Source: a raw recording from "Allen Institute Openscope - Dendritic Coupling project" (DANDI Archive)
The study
Awake head-fixed mice, free to run on a wheel, watch Gabor-patch sequences and natural movies whose patterns are violated in later sessions. A dual-beam two-photon mesoscope records two depths of a visual cortical area at once, to ask whether coupling between apical dendrites and cell bodies depends on how well visual input matches predictions.

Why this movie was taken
It is one recording of many, an excerpt not chosen for what it shows, with regular sequences and no violations. Female mouse 647715 (Rbp4-Cre;Camk2a-tTA;Ai93, 152 days), lateromedial visual area. GCaMP6f in layer 5 pyramidal neurons brightens as calcium rises with activity. Left panel: nominal 40 µm, aimed at apical dendrites; right: nominal 352 µm, aimed at cell bodies. Bright cells may ghost at the same spot in the other panel (crosstalk). Blank screen 0 to 9.8 s, then Gabor sequences to 50.1 s (four 0.3 s images and a 0.3 s blank, every 1.5 s). Mean running speed 0 to 3 cm/s. Recorded at 9.5 Hz, motion-corrected and denoised by the authors; 3 raw frames averaged per frame (about 0.31 s), so single images are barely resolved. Contrast is fixed, but separate for each panel; scale not recorded.

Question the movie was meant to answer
Which structures in each plane change brightness, when, and is there any relation to the stimulus, to running or between the planes?

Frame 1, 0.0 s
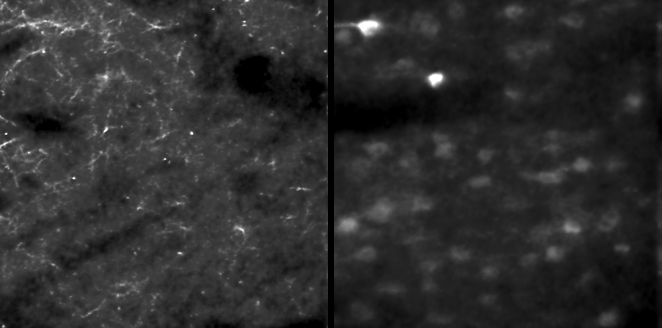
Layer 5 pyramidal neurons, the main output cells of cortex, span the two planes filmed here: their cell bodies lie deep, and their apical dendrites climb to layer 1 and branch into a tuft. In these cells generally, basal dendrites near the soma gather much of the feedforward and local input, while the tuft receives feedback from higher areas. Spikes travelling back up the trunk, or calcium spikes started near the tuft, can link the two compartments. GCaMP6f reports the resulting calcium entry, so the experiment can ask how tightly tuft and soma are coupled when visual input is predictable.

Now the mouse faces a blank screen, so any activity is spontaneous or tied to its behaviour. In the superficial plane, thin branched dendrites and scattered puncta stand out from diffuse neuropil, densest on one side, with blood vessels leaving dark gaps. In the deep plane, dozens of somata are dim, consistent with low calcium, whereas two are very bright, one with a process attached. Those two may be firing, or may carry high indicator levels or chronically raised calcium; a single frame cannot separate these. Nor does it show which dendrites belong to which somata.

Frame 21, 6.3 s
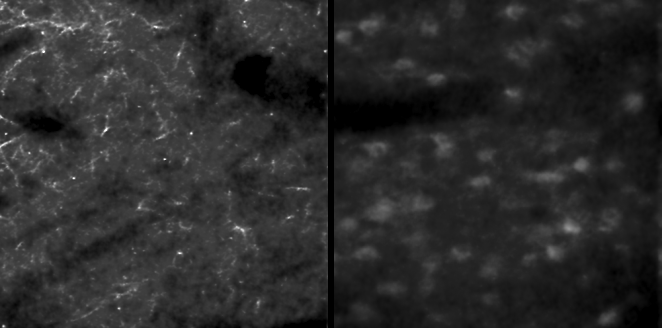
The two very bright deep cell bodies were in the falling phase of calcium transients, so the earlier alternatives of high indicator level or chronically raised calcium no longer fit. Both dim sharply within 0.9 s and approach the level of their neighbours by about 2.2 s, and the process attached to one fades with it. The spiking that probably raised their calcium therefore ended near the start; pumps and exchangers then cleared it as GCaMP6f released its calcium. A third soma near the same edge dims too.

Two other neurons then fire briefly: a soma in an elongated cluster rises modestly at 2.8 s, and an isolated one beyond the tip of the large vessel flares at 5.7 s. Each fades within about 0.6 s, as after a few spikes. With the screen still blank, none of this was driven by the Gabor sequence.

In the superficial plane, a diffuse patch at the same spot as one bright soma fades with it: probably crosstalk, not tuft activity. A few dendrite segments look different by 6.3 s, but the vessel outlines shift as well, so slight movement in depth could explain this. No tuft-soma coupling can be claimed.

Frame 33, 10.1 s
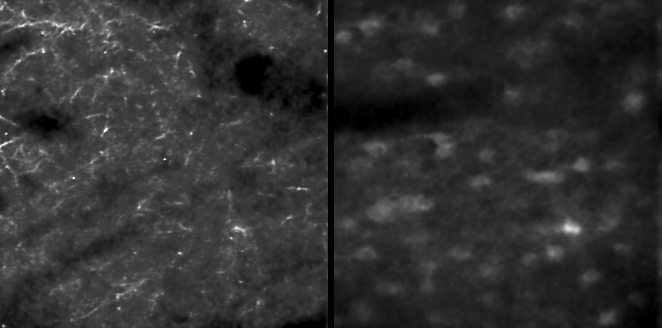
Individual layer 5 neurons fire sparsely while the screen is blank, and then the tissue brightens broadly as the Gabors begin. One soma below the large deep vessel flares at 6.9 s and has nearly returned to baseline by 7.6 s, as expected for GCaMP6f after a brief burst of spikes. A soma at the edge of the field brightens more weakly with it.

At 8.5-8.8 s a few superficial dendrite segments brighten and fade by 9.5 s, with no matching somatic flare. This could be local dendritic calcium entry, or the tuft of a neuron whose soma lies outside the deep plane.

At 10.1 s, just after the first Gabors, diffuse signal between the cell bodies stands about 17% above its blank-screen level in the deep plane and 6% in the superficial one. Nearly all somata rise slightly, and one already visible soma brightens clearly. The neuropil pools dendrites and axons, so the onset of patterned vision probably drives many weak inputs together. Stray screen light is less likely, since the dark vessels gain much less. One onset cannot prove a response in any single cell.

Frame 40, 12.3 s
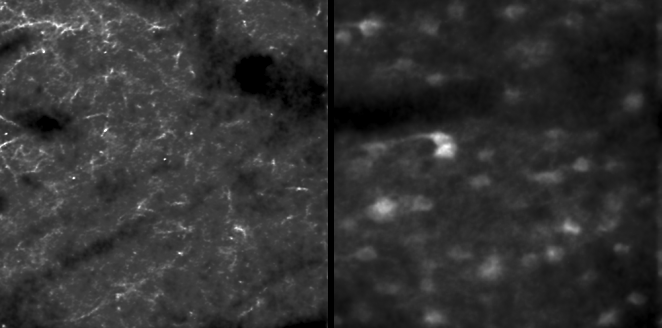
Individual layer 5 neurons fire in turn rather than together. The soma rising at 10.1 s peaks around 10.4 s and then decays, so it was a genuine calcium transient. A soma near the edge flares by 10.7 s and peaks at 11.0 s, and one beside the large vessel flares at 11.0-11.3 s. As that one fades, its touching neighbour and attached process brighten at 12.3 s, probably a separate neuron. Three other somata rise in the same frame.

In the superficial plane a thin segment beside the small vessel and a nearby spot flash together at 11.0 s, about 1.2 s into the first sequence. At 11.7 s a branched dendrite in the corner of the field brightens strongly, along with a soma at the matching deep position. The dendrite extends well beyond the soma's outline and is near baseline at 12.3 s, whereas the soma is still clearing calcium until about 12.6 s, so neither looks like a simple ghost of the other. They could be one neuron whose spikes invade its tuft, but one coincidence cannot show it.

Gabors may drive some firing, but the first soma does not flare again during the second sequence.

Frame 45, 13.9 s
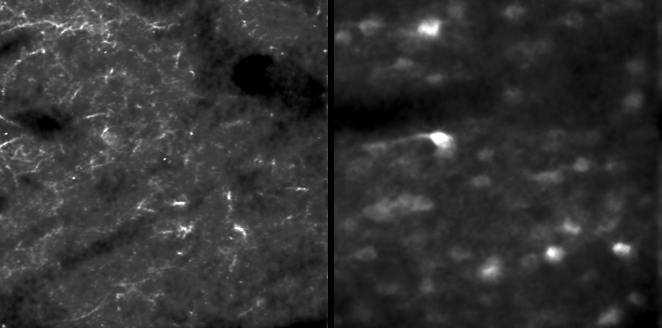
Layer 5 neurons keep firing in succession, and one now stays active rather than giving a brief burst. Beside the large vessel, the upper cell of the touching pair and its process remain bright from 12.6 s to 13.9 s while the lower cell fades. This supports two separate neurons and suggests that the upper one keeps spiking. Elsewhere, one soma brightens at 12.6 s, another briefly at 12.9 s and a third at 13.2 s. This staggering could mean that cells prefer different images in the sequence, but repeats are needed to tell.

At 13.9 s two distant somata flare together as several superficial dendrite segments brighten; all were rising faintly at 13.6 s. The segments do not lie over either flaring soma, so a direct ghost is unlikely. Spikes invading a tuft are possible, but one coincidence cannot link them. The faint superficial patch over the vessel-side cell is probably crosstalk.

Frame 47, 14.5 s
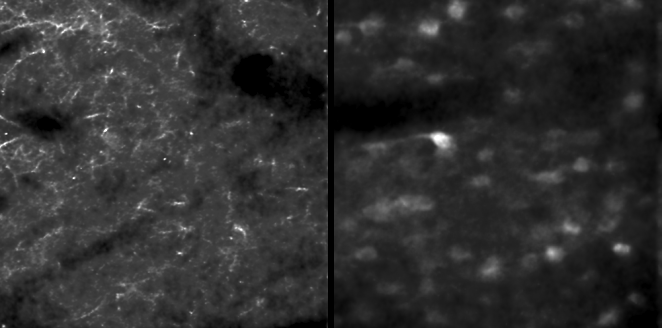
Most of the activity that peaked around 13.9 s is now ending, as calcium is cleared from both somata and dendrites. The two distant somata that flared together dim through 14.2 s and 14.5 s. The superficial segments follow, but not in step: one branched cluster is already dropping at 14.2 s, while a short segment near it and a thicker one peak then and fade by 14.5 s. They may be separate dendrites, or branches of one tuft that took up different amounts of calcium. Their overlap with the somatic decay is weak evidence for coupling, since GCaMP6f's own kinetics would make unrelated transients fade alike.

Beside the large vessel, the upper cell and its process stay at or near the top of the display range, so that neuron is probably still spiking. A previously faint soma at the field's edge rises at 14.2 s and stays bright at 14.5 s.

The thin segment beside the small superficial vessel flashes again at 14.2 s, during the closing blank of the third sequence and at nearly the phase of its 11.0 s flash. Two events are too few to show stimulus locking.

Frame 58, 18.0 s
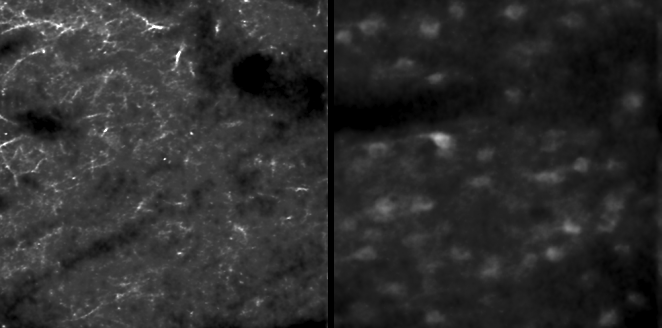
Layer 5 somata keep firing in small, brief groups, and the dendrites now become active while most somata are quiet. At 14.8-15.1 s two cells in the elongated cluster and a third nearby flare together, then fall close to baseline by 16.4 s. Shared input is possible. The flare starts about 0.5 s into the fourth sequence but does not recur in the next two, which weighs against reliable stimulus locking of these cells. Other somata peak around 15.8 s, 16.1-16.7 s and 17.3 s.

The vessel-side cell stays at the top of the display range until 17.0 s, then dims with its process, so spiking probably continued until then.

The thin segment beside the small superficial vessel flashes again at 15.4 s, about 1.1 s into the sequence and close to the phase of its two earlier flashes. Other superficial segments flash at 16.1-16.4 s and fade soon after. At 18.0 s several brighten strongly, including thick ones near the upper vessel, without a comparable somatic flare. Local dendritic calcium entry or tufts of unfilmed neurons could explain this; a small depth shift may contribute.

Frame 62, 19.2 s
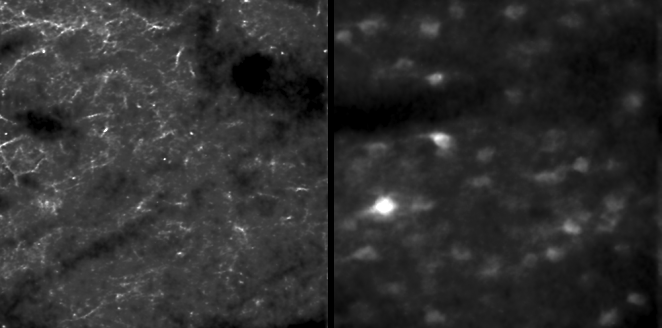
Superficial dendrites complete a calcium transient before the deep cells reach theirs. The thick segments near the upper vessel peak together at 18.3 s and are much dimmer by 18.9 s while the vessel outlines barely move, so genuine calcium entry now looks likelier than a depth shift. Their shared timing suggests branches of one tuft, but no soma flares strongly with them.

The vessel-side cell and its process brighten again, peaking at 18.6 s, probably from renewed spiking. Spikes cross a dendrite within milliseconds, so this lag argues against one shared spike. A soma across the vessel also brightens and stays raised.

At 18.6 s the segment beside the small superficial vessel and its companion spot flash together again. All four of the segment's flashes so far (11.0, 14.2, 15.4 and 18.6 s) come 1.1-1.4 s into a sequence, a first hint that late images or the closing blank drive this dendrite.

At 19.2 s a soma in the elongated cluster flares strongly within one frame, probably from a spike burst. The superficial patch at its position is probably crosstalk; no clear dendritic flare accompanies it.

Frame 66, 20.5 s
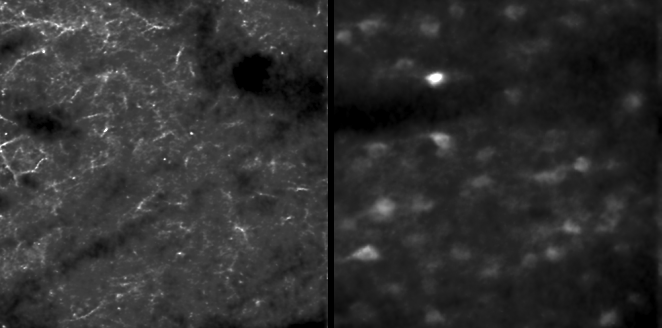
Layer 5 somata again take turns. The soma in the elongated cluster stays near its maximum through 19.5 s, then fades smoothly with its attached process to a small residue by 20.5 s. This suggests that its burst ended around 19.5 s and that calcium was then cleared. The superficial patch over it disappears as it dims, supporting crosstalk.

Meanwhile, a triangular soma near the field's edge rises at 19.9 s, peaks at 20.2 s and begins to dim. The soma across the vessel, still mildly raised, flares abruptly at 20.2 s and remains bright at 20.5 s, probably from a new burst. The vessel-side cell loses about 40% of its signal over the interval, with a brief recovery at 20.2 s, so its spiking is weakening.

These rises straddle the end of the seventh sequence and the start of the eighth at about 20.3 s. The triangular cell's began before that onset, so the eighth sequence cannot have triggered it; a response to the seventh remains possible. Superficial dendrites show only weak, scattered changes and no flare comparable to the somatic ones, so these transients bring no clear evidence of tuft-soma coupling.

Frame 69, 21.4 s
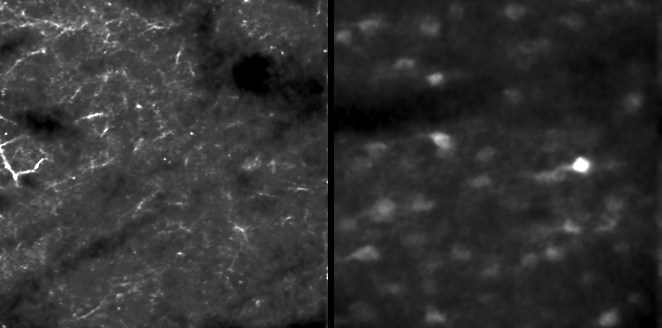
A layer 5 soma at the end of a second elongated cluster, on the far side of the field, and a distant superficial dendrite build up calcium together, the clearest cross-plane coincidence so far. The soma brightens by 20.8 s, and by 21.1 s is at the top of the display range with its process lit; it stays there at 21.4 s, as expected from several spikes. A thick, looped and branched dendrite at the opposite edge also brightens markedly at 20.8 s, peaks around 21.1 s and shrinks slightly by 21.4 s. It lies far from the soma, so a direct ghost cannot explain it. Neither had flared before, and the shared onset fits spikes invading one neuron's tuft. In visual cortex, almost all tuft transients are also seen in the cell's own soma (PMC6974354). One event still cannot exclude shared input.

The soma across the vessel dims smoothly as its burst's calcium is cleared, and the triangular cell fades. The segment beside the small superficial vessel and its companion spot flash again at 21.4 s, about 1.1 s into the eighth sequence, the late phase they have kept before; a visual response is becoming plausible.

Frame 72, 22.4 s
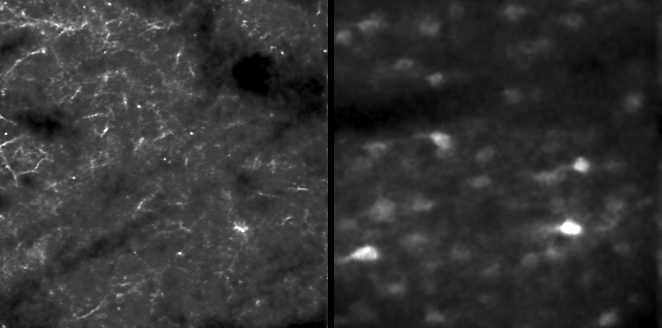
Layer 5 activity passes to two other somata as the previous burst is cleared. A cell near the second elongated cluster, the one that fired as the Gabors began, and a triangular one near the opposite edge both rise by 22.1 s and brighten further by 22.4 s, when the first reaches the top of the display range; both are probably spiking repeatedly. The ninth sequence began at about 21.8 s, so a visual response is possible, but earlier onsets brought no such pair.

Superficial signal rises directly over both cells, as a compact star-like patch and a diffuse one. This is probably mostly crosstalk, although a dendrite already lay near the first, so some tuft activity cannot be excluded.

The looped dendrite drops sharply by 21.7 s, while the soma that rose with it dims slowly and is still bright at 22.4 s. Thin processes often clear calcium faster than somata, and weak continued spiking may light the soma without reaching the tuft, so the mismatch is compatible with one neuron.

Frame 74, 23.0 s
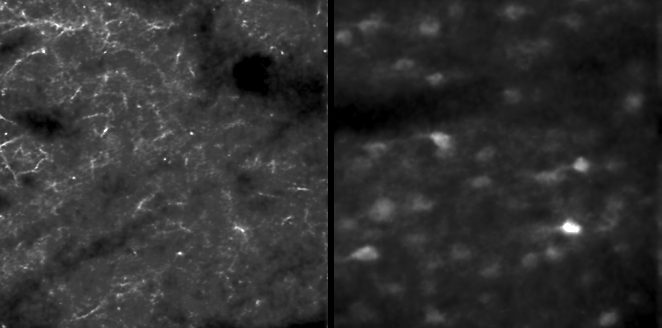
The two layer 5 cells that rose together are now clearing calcium, and no new strong burst replaces them. The triangular soma and its process dim steadily through 22.7 s and 23.0 s, so its spiking probably stopped soon after 22.4 s. The cell near the second elongated cluster stays at the top of the display range, but its saturated core shrinks, which suggests that it has also passed its peak; clipping hides how fast it falls. Two faint somata near the triangular cell lose their small elevation as well, while the vessel-side cell dims only slightly.

The superficial patches shrink with the somata beneath them, supporting crosstalk. Over the still-bright cell, the star-like patch thins to a short branched segment, probably the dendrite already there.

No other dendrite flares strongly. These decays fall within the ninth sequence, whose later images therefore bring no obvious new population response, and they add no evidence for tuft-soma coupling.

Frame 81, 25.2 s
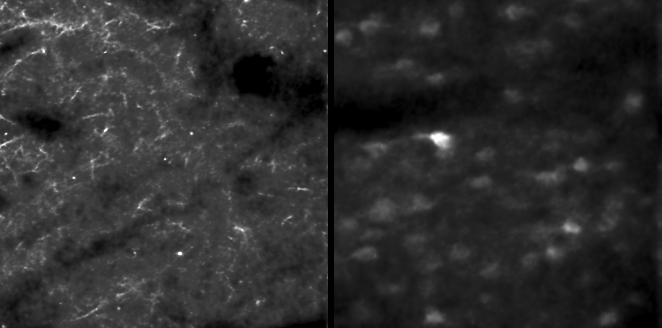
The vessel-side neuron, only weakly active since 18.6 s, starts a strong new burst. It stays moderately bright through 24.9 s, then its soma and attached process flare within one frame at 25.2 s while its touching neighbour changes little, supporting two separate cells. This comes about 0.4 s into the eleventh sequence, whereas its 18.6 s peak came late in a sequence.

The cell near the second elongated cluster leaves saturation by about 23.6 s and falls to a small residue, as expected when calcium from a burst is cleared; the triangular cell also fades. The short branched segment over the former persists as the soma dims, confirming that it is a real dendrite rather than a ghost.

Superficially, a short dendrite brightens at 23.6 s and another near the upper vessel at 24.0 s, when a small soma above the triangular cell rises briefly. A compact spot then flashes at 24.9 s, one frame before the vessel-side burst, and is already fading at 25.2 s. Its lead and its silence during that cell's earlier bursts argue against one neuron. No other clear dendritic flare accompanies the somatic burst.

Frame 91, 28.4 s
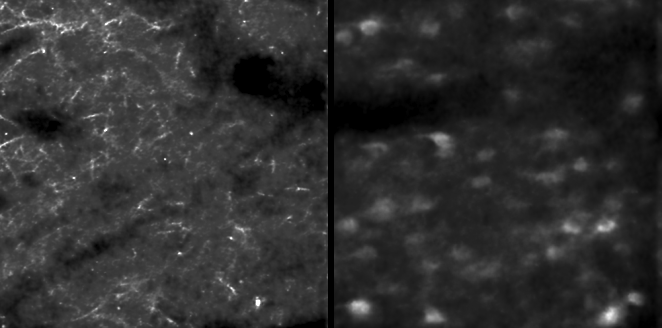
The corner dendrite that lit up at 11.7 s fires again, now without a somatic flare. At 26.2 s the same thick branch and its side branches reach the top of the display range, then largely fade by 26.8 s. The soma that rose with it at 11.7 s stays near baseline, which weakens that pairing. In visual cortex almost all tuft events are also seen in the cell's own soma (PMC6974354), so a soma outside the deep plane is likelier than an isolated dendritic spike.

The vessel-side cell is already clearing calcium then. It bursts again by 27.4 s and fades by 28.4 s; its two flares fall at different sequence phases. The segment beside the small superficial vessel and its spot flash at 27.7 s, about 1.4 s into a sequence, again their usual late phase.

A short dendrite near the superficial edge brightens over 27.4-27.7 s, and an edge soma flares at 27.7 s. By 28.4 s at least five scattered somata are brighter, so firing is briefly more collective. This comes about 0.6 s into the thirteenth sequence; shared visual or behavioural input is possible. A branched segment and a compact spot brighten superficially, the spot one frame earlier, but this coincidence cannot establish coupling.

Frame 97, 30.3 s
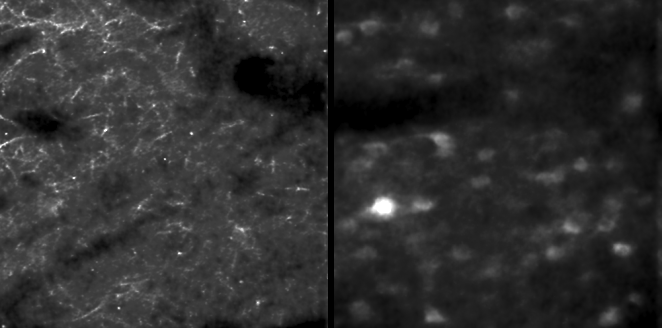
The brief collective firing ends, and one neuron of the elongated cluster bursts twice. The somata raised at 28.4 s dim unevenly: the one across the large vessel fades by 29.0 s, while two near opposite corners stay bright to about 29.0 s and then decline, so their spiking probably ended at different moments. The superficial branched segment fades by 28.7 s and the compact spot by 29.0 s, with no strong dendritic flare following.

The cluster soma that burst at 19.2 s rises sharply at 28.7 s, peaks at 29.0 s, partly clears its calcium by 29.9 s, then saturates at 30.3 s. Its two rises come at similar phases, about 0.9 s into the thirteenth and fourteenth sequences. That is a hint of stimulus locking, but its earlier rises came at about 1.0 s (12.3 s), 0.5-0.8 s (15.1 s) and 0.4 s (19.2 s) into a sequence, so its phase varies and most sequences bring none. Its neighbour, which flared with it at 15.1 s, now brightens alone at 29.9 s and dims as the second burst begins, so it is a separate neuron. An edge soma also rises at 29.9 s.

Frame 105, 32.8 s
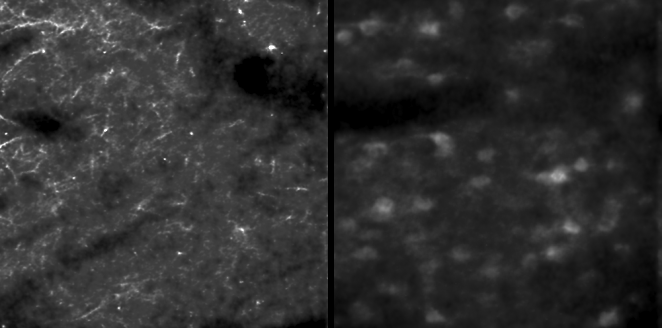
The layer 5 neuron that burst twice does not burst a third time, which weakens the hint of stimulus locking. It stays at the top of the display range at 30.6 s, then clears its calcium steadily through the fifteenth sequence, with no new rise near 31.7 s, the matching phase. The superficial patch at its position fades too, probably crosstalk.

The vessel-side neuron and its process flare at 30.6 s, around the fourteenth sequence's closing blank, and decay close to baseline by 32.5 s. Several of its earlier rises also came late in a sequence, but not all, and most sequences bring none. A soma in the second elongated cluster brightens at 32.5-32.8 s, just after the sixteenth onset.

A compact superficial structure beside the upper vessel flashes modestly at 30.6 s with the vessel-side cell, but brightens more strongly at 32.5-32.8 s, joined by a nearby segment, while that soma is quiet. No soma flares at the matching deep position, so this is probably dendritic calcium entry, but the mismatch argues against consistent coupling with that cell.

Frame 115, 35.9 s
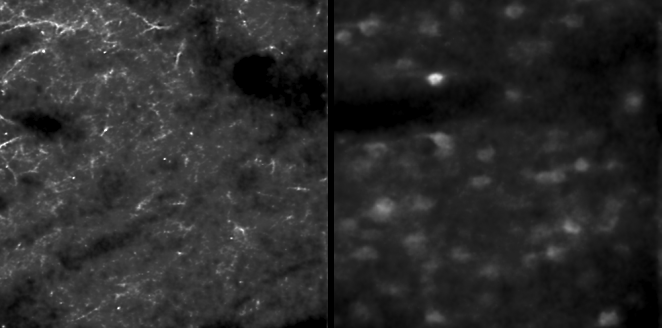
Layer 5 neurons pass firing from cell to cell, while two superficial dendrites make strong, brief calcium transients. The vessel-side cell and its process flare by 33.4 s with a faint soma near the far edge. Its last three bursts (near 27.4, 30.6 and 33.4 s) all fall late in a sequence, a modest hint of stimulus locking, but the sequences between brought none. A corner soma flares at 33.7 s. At 34.4 s the cluster cell that burst twice fires again with a nearby soma; the latter largely clears by 35.0 s.

The thick corner dendrite of 11.7 and 26.2 s brightens at 33.4 s, saturates at 33.7 s and is near baseline by 34.4 s. The corner soma peaks with it but was silent during the 26.2 s event, and the soma paired with the dendrite at 11.7 s is now silent, so neither is a steady partner; an unfilmed soma is likelier.

A soma across the large vessel rises at 35.0 s, peaks at 35.3 s and stays bright at 35.9 s. A distant short dendrite rises and peaks alongside it, then clears sooner. A ghost is unlikely, but the same soma's burst at 20.2 s had no such partner.

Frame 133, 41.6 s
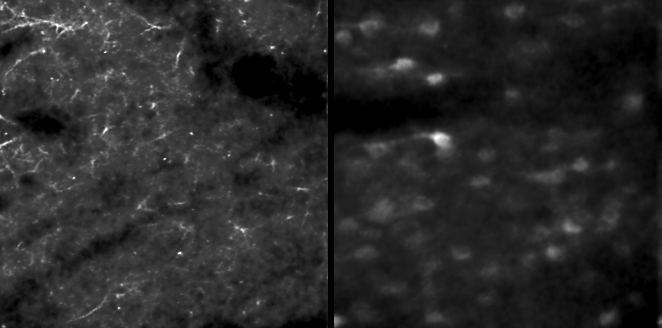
A superficial tuft fires together with two deep somata, but not its former partners. Three segments beside the upper vessel, the same that flashed at 18.3 s, begin to brighten by 37.8 s, saturate at 38.1-38.4 s and are near baseline by 39.7 s. Their repeated joint rise supports branches of one tuft. An upper soma begins to rise at 37.8 s and peaks at 38.1 s, and another peaks at 38.4 s, so spikes invading the tuft are possible. Neither soma flared with the tuft at 18.3 s, however, and both fired earlier without it. At 40.3-40.7 s the thick corner dendrite makes its fourth strong transient, with a thin dendrite, a compact spot and one deep soma alongside.

The vessel-side neuron rises at 36.6 s, peaks again near 37.8 s, decays, then bursts at 41.6 s, about 0.3 s into a sequence. The compact structure beside the upper vessel flashes at 36.6 s and weakly at 37.8 s with it, so a loose association is possible. The segment beside the small vessel flashes at 41.0 s, again late in a sequence.

The soma across the large vessel bursts again at 37.2 s, clears by 38.8 s, then rises at 41.6 s with its neighbour and a corner soma.

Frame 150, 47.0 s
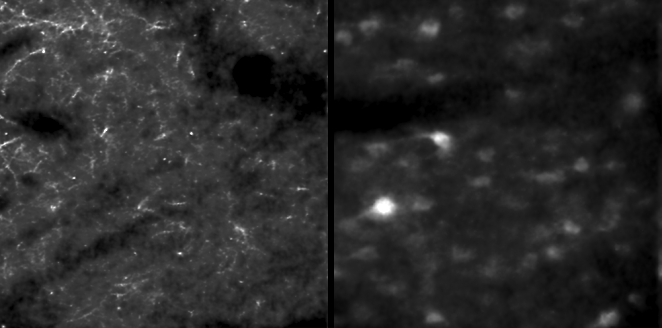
A soma and a superficial dendrite flare together, then layer 5 neurons briefly fire as a scattered group. At 41.9 s the neighbour of the soma across the vessel reaches the top of the display range, its only strong burst so far. A thick superficial branch near the corner dendrite rises in the same frame, peaks at 42.2 s and fades by 42.9 s. They do not overlap, so a ghost is unlikely, and spikes invading a tuft are possible. Two other somata also burst then, but their earlier bursts left this branch quiet.

At 43.5 s at least three well-separated somata are bright, about 0.7 s into a sequence. Their phase resembles that of the 28.4 s group, but at 45.1 s most cells are quiet, so a reliable response remains doubtful. One upper soma is bright at 44.1 s, dims by 45.1 s, then saturates at 46.0 s.

In a touching pair, the smaller cell leads at 43.5 s, whereas the larger flares at 45.4 s and saturates at 47.0 s, supporting separate neurons. The vessel-side cell bursts near 43.2, 45.7 and 47.0 s, falling by about half between. A branched superficial signal beside the saturated upper soma at 46.0 s was absent during that soma's earlier strong bursts, so it is probably a real dendrite; the patch at 47.0 s is probably crosstalk.

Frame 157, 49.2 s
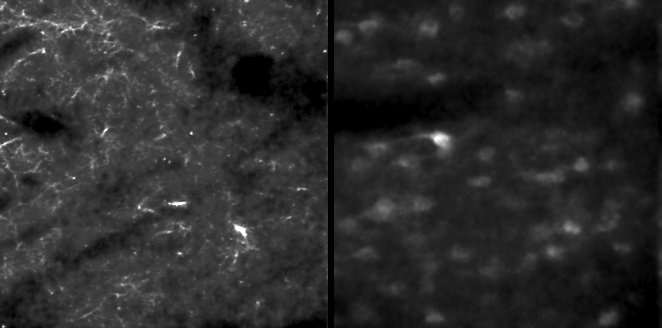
Two superficial dendrites make an abrupt, strong calcium transient while most layer 5 somata below stay quiet. A short segment and a thicker, branched one reach the top of the display range together at 49.2 s, having been near baseline at 48.8 s. The same two rose together at 14.2 s, so they are probably branches of one tuft. The branched one lies over a deep soma that changes little, and no new somatic flare matches them, so ghosts are unlikely. The edge soma that flared at 13.9 s with the earlier event is still quiet, which weakens that pairing. Spikes from an unfilmed soma or a dendritic calcium spike could drive them. The event comes about 0.4 s into a sequence, the earlier one about 1.1-1.4 s, so no phase is shared.

Below, the larger cell of the touching pair leaves saturation by 47.3 s and falls to a small residue by 48.5 s, as expected after a burst ends; the superficial patch over it fades too, supporting crosstalk. A corner soma rises briefly at 47.3 s. The vessel-side cell peaks at 47.3 s, loses about 40% of its signal by 47.9 s, then brightens again by 48.5 s, probably through renewed spiking.

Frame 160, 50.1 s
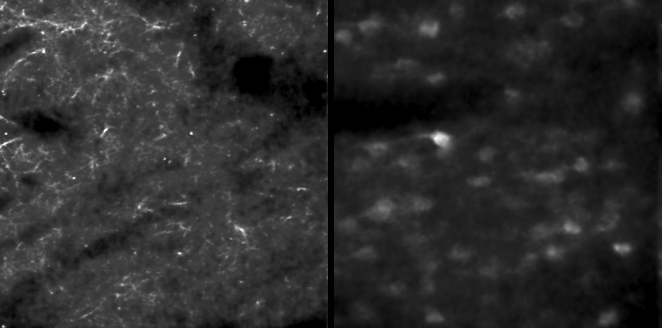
The two superficial dendrites are clearing their calcium quickly and in parallel. Both are already smaller and dimmer at 49.5 s, and by 49.8 s they are close to baseline, leaving thin segments and fine side branches at 50.1 s. The shared decay fits one brief event in a single tuft, but GCaMP6f kinetics would make two separate transients fade alike. The deep soma beneath the branched dendrite barely changes throughout, which further weakens a ghost.

Layer 5 firing then moves to other cells. A soma near the far edge flares at 49.8 s and stays bright at 50.1 s, when one in the opposite upper part of the field also brightens. Both rise only as the dendrites fade, so the spikes behind these flares cannot have started the dendritic event. They fall about 1.0 and 1.3 s into the sequence, with no broad population response. The vessel-side cell remains bright, probably through continued spiking. These transients again show no consistent tuft-soma pairing or stimulus locking.

